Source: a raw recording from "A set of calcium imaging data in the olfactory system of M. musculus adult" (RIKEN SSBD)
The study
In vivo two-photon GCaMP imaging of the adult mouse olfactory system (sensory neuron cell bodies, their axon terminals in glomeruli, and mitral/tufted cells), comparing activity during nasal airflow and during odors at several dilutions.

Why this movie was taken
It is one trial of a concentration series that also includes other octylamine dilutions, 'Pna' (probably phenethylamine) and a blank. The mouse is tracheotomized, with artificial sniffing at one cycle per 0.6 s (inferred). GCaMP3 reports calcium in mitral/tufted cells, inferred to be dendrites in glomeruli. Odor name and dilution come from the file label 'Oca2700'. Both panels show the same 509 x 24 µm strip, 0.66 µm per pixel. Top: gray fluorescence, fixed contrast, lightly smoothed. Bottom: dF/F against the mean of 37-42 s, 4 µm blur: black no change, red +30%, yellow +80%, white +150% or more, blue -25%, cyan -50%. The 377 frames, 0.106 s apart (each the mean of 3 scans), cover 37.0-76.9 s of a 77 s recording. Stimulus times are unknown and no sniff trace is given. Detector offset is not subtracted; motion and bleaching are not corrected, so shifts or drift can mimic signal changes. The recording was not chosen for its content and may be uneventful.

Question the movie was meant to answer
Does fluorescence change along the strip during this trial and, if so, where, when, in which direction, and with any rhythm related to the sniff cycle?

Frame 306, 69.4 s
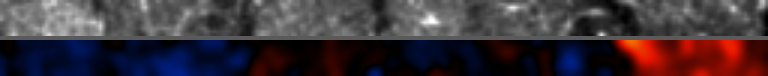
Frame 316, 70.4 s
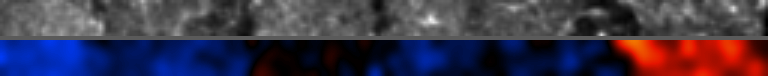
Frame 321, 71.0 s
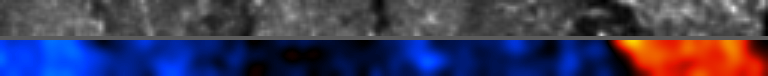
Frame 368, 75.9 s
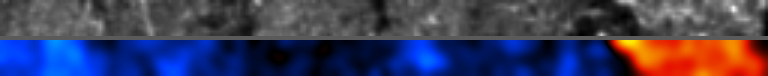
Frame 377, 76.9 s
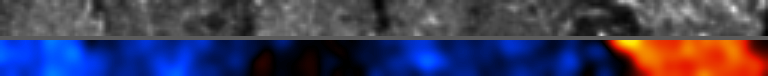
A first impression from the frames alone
Tufts that responded to octylamine rise again, long after the main response, when the sniff-rate beat stops everywhere else. From about 70.4 s the other beating patches sink and lose their 0.6 s rhythm. The responding glomerulus instead climbs from roughly +17-25% to +40-45% and holds there to the end with no beat, about 21 s after onset. According to the notes, the same tufts fall at this moment in the blank and 'Pna' trials and rise with octylamine at 1:300, so the rise depends on the odor. A drive that outlasts the odor and is held down by airflow is not predicted by the background. Candidates (inference): octylamine retained in mucus and no longer swept away; airflow-recruited inhibition from other glomeruli being released; self-sustained tuft depolarization. Octylamine is a primary amine, and amine-sensing TAAR glomeruli are known to be very sensitive, so tight binding to such a receptor is a further guess.

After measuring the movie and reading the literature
Glomerulus still active after octylamine rises again
In one mouse, a smell-relay spot still weakly active after octylamine rose again in both octylamine trials when sniff-paced activity elsewhere stopped, and at the weaker dose it had been dimming with each sniff instead of brightening.

Not testable here: whether airflow really stopped (no flow trace), how much octylamine remained in the nose, and whether inhibition is involved. These limit the cause, not the observation.

The strip holds several glomeruli that brighten with each artificial sniff, every 0.6006 s. Octylamine strongly activates the one at the dim end, and its activity then falls without reaching baseline. At about 70.2 s the sniff beat ends elsewhere and 5 of 5 other patches darken. The octylamine glomerulus climbs from +24% to +43% dF/F and stays there to the end. The reader's observation holds in place, time, direction and size. One detail is weaker: after the step a small sniff-frequency component remains in this glomerulus (third of 38 frequencies).

Sideways movement does not explain it: shifts are at most 0.07 um, internal structure is preserved, and the rise follows the odor map. The rise occurs in 2 of 2 octylamine trials and is a fall in 3 of 3 others. A second glomerulus, strongly driven by Pna, keeps no residual activity and does not rise in 2 of 2 Pna trials.

Before the step, in the main movie, the same glomerulus beats upside down. It is brighter at the reference peak in 26 of 27 cycles before odor and in 0 of 11 after it, while the other five patches stay upright in 11 of 11, as does this glomerulus in the blank. Averaging three scans per frame cannot invert one glomerulus alone. A sniff that lowers activity fits the reader's idea that airflow was holding the tufts down.

Several results cut against a simple version. At 1:300 the rise is at least as large, slower, and preceded by a ramp, yet no inverted beat is seen (5 of 12 cycles upright). Small residuals after Pna do not invert the beat. A residual response delayed by half a cycle would also look inverted, though it would not explain a lasting rise. I therefore give net suppression by airflow 0.65.

How airflow would suppress is open. Clean air may remove octylamine leaving mucus or tubing, or it may recruit inhibition. At 1:300 three neighbours were nearly silent and fell by 3 points or less, so they are unlikely sources; others remain possible. A TAAR identity is untested.

The nearest paper opened reports suppression by clean-air inhalation and prolonged mitral responses. A beat that flips sign after odor, followed by a rise when sniffing ends, was not found. The probable source paper could not be read and may show these phases. All of this is one glomerulus in one mouse.

Decisive tests: record flow and nasal odor, stop flow at several delays, image sensory axons in this glomerulus, and block local inhibition.

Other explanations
1. Airflow-recruited inhibition released (about 0.3, as mechanism). For: prompt rise and mirrored beat at 1:2700. Against these neighbours as source: at 1:300 patches C, D and E barely beat (1.6, 1.1, 0.9%) and fall only 3.0, 2.3 and 0.1 points, yet the responder rises by 70. A and B fall by 22 and 10, and sources outside the strip are unseen, so it is not excluded.
2. Tufts self-sustained after strong activation (about 0.1). The Pna-driven glomerulus C (peak +49% dF/F) keeps no residual and does not rise in 2 of 2 Pna trials, so strong activation alone is not enough.
3. Phase shift of residual excitation by half a cycle, without suppression (about 0.15). Accounts for the inverted beat as well as suppression does, and fits the known odor-dependent phase; does not by itself account for the sustained rise.
4. Focus or motion (about 0.03). Lateral shift excluded to about 0.08 um; axial shift not excluded, though the sign differs between trials in the same glomerulus.
5. Pulsed flow switched to continuous flow, or odor line leakage when suction ended, rather than a simple stop. Falls below the beat troughs in several patches favor a stop, but D and E at 1:300 do not show this. Open.
6. TAAR glomerulus with tight binding: not tested.
7. Bleaching, saturation, display scaling: excluded by opposite signs in the same frames and few ceiling pixels.
8. Averaging or excerpting: each frame averages 3 scans (0.106 s), so about 5.7 frames per cycle; this blunts the beat but cannot invert one glomerulus while five stay upright. Blur could mix neighbours' light into it, but only with the upright sign. The dF/F reference (37-42 s) and unsubtracted offset change sizes, not signs. The excerpt starts at 37 s, so when sniffing began is unseen; it ends at 77 s, so how the rise ends is unseen.

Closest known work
Nearest opened: PMC6597857 (passages read). Artificial inhalation with two-photon imaging in mouse; reports inhalation-linked suppression of mitral/tufted calcium, also by clean air alone, and mitral responses outlasting sensory input. Left as new: one glomerulus whose airflow beat changes sign after an odor (1 trial), and its rise when sniff-paced activity ends (2 trials).
PMC8059884 (passages read): slow return of glutamate input after odor in some glomeruli; suppressed M/T calcium nearly always matched by suppressed glutamate. No airflow stop in the passages read.
PMC13116878 (passages read): airflow drives basal glomerular activity; explains the fall elsewhere.
PMC12506969 (passages read): airflow engages bulbar inhibition, in general.
PMC3578271 (passages read): OFF responses at odor offset, 2-3% of cells and glomeruli; here the rise comes about 9 s after odor offset.
PMC6056506 (passages read): TAAR glomeruli very sensitive to amines; octylamine not found in passages read.
PMC6826284 (passages read): sorption of soluble odors; no post-flow rise found.
PMC3027679 (no matching passage) and PMC3398873 (only references matched): nasal flow rate and bulbar response.
PMC3761593 (odor afterimage) and PMC6596515 (airflow patterns): not readable; either could hold a closer case.

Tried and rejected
A check failed (missing module) and the first registration failed, redone in a check. Rejected: lateral motion, saturation, bleaching, global brightness change. Rejected: late rise as a general feature of strongly driven glomeruli (0 of 2 Pna trials in glomerulus C). Rejected: the 1:300 rise as mere continuation of its ramp (3.2 points/s would add about 17 points by 75 s; about +83 observed). Sought and not found: an inverted beat at 1:300 (5 of 12 cycles upright; 2 of 6 in the last part, which leans to inversion but does not show it) or with the small Pna residuals. Corrected: inverted cycles from 13 of 13 to 11 of 11 after removing cut edge cycles. Ten searches found no report of a post-odor rise on stopping airflow.

